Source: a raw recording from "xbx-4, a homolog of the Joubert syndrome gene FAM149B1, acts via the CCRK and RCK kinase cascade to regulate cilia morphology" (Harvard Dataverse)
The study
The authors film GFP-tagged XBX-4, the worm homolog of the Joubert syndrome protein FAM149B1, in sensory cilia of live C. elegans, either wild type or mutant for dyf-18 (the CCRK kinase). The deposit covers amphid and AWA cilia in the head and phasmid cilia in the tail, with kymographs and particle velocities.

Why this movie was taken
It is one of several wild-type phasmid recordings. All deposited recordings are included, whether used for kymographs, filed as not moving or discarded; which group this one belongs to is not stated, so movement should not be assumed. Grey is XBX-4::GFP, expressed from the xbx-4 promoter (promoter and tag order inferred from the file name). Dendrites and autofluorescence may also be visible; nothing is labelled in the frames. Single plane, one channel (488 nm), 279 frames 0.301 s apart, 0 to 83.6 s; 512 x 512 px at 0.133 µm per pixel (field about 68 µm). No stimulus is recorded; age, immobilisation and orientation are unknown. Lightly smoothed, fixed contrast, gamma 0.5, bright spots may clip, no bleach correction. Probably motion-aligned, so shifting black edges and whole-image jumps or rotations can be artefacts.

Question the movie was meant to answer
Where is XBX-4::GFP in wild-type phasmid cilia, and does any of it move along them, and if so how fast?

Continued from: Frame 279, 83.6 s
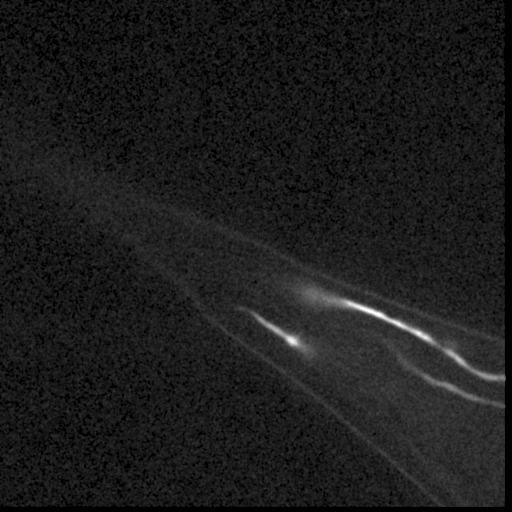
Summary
Phasmid neurons end in tail cilia that make no protein, so XBX-4 must enter at the ciliary base by diffusion or IFT, or be retained there. XBX-4::GFP fills a cilium about 9 µm long, or two overlapping. Its strongest pool lies at the presumed base, followed by a dip, about 4 µm of labelled shaft and a much dimmer outer stretch. It also labels two probable dendrites. This arrangement persists from 0 to 83.6 s. Against it, two faint trains run tipward, from 13.8 and 24.7 s.

The cilium dims slowly to about 55% of its starting signal by 76 s, then regains a quarter to a third within about 2 s after 78 s. The fainter dendrite brightens with it while the blurred end of the brighter process dims, so the tail was probably tilting through focus; bleaching may add to the rest. Until about 50 s the tissue forward of the cilium also twitches repeatedly, most strongly at 22.9 s (about 0.4 µm), and recovers within about half a second, probably through weak muscle contractions. Swellings on the brighter process stay in place, and neither dendrite remodels.

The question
The movie answers this largely. XBX-4::GFP lies along the cilium, concentrated at its presumed base, and in probable dendrites (0.0, 34.9, 60.1, 76.7 and 83.6 s). Base and tip are inferred from shape, without a marker. Some of it moves: along the shaft there is an excess of tipward over headward motion, strongest near 1 µm/s. Two single trains rise clearly above chance, one at about 1.1 to 1.35 µm/s (13.8 to 17 s) and one at about 0.75 to 0.95 µm/s (24.7 to 29.6 s). Both speeds fit kinesin-2-driven IFT. Each stands only about 7 to 10% above its surroundings, so most XBX-4 is retained or in balanced turnover. Return traffic is unresolved, because a headward train of the same brightness would often be missed. Two trains do not give a reliable average.

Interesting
1. The fainter dendrite curves away from the visible cilium's base (60.1, 76.7 s), while averaging the whole movie brings out two very faint strands leading headward from that base. Those are better candidates for this cilium's PHA and PHB dendrites, and the fainter process may accompany the brighter one toward the opposite phasmid. Confidence is moderate in one plane. A z-stack with dye filling or PHA and PHB markers would trace the connections.

2. The dip just beyond the basal pool and the drop in signal about 5 to 6 µm out could mark the transition zone and the change from doublet to singlet microtubules [PMC4263411]. If so, XBX-4 favours the base and the doublet region. The profile is clear, the assignment a guess, and two overlapping cilia could distort it. Co-labelling with a transition zone marker and a doublet-region marker would test it.

3. The brighter process carries stationary swellings and a side bulge. They could be local widenings or retained vesicles containing XBX-4. I am fairly sure they do not travel, but unsure what they are. A membrane marker, vesicle marker and photobleaching would separate shape, storage and exchange.

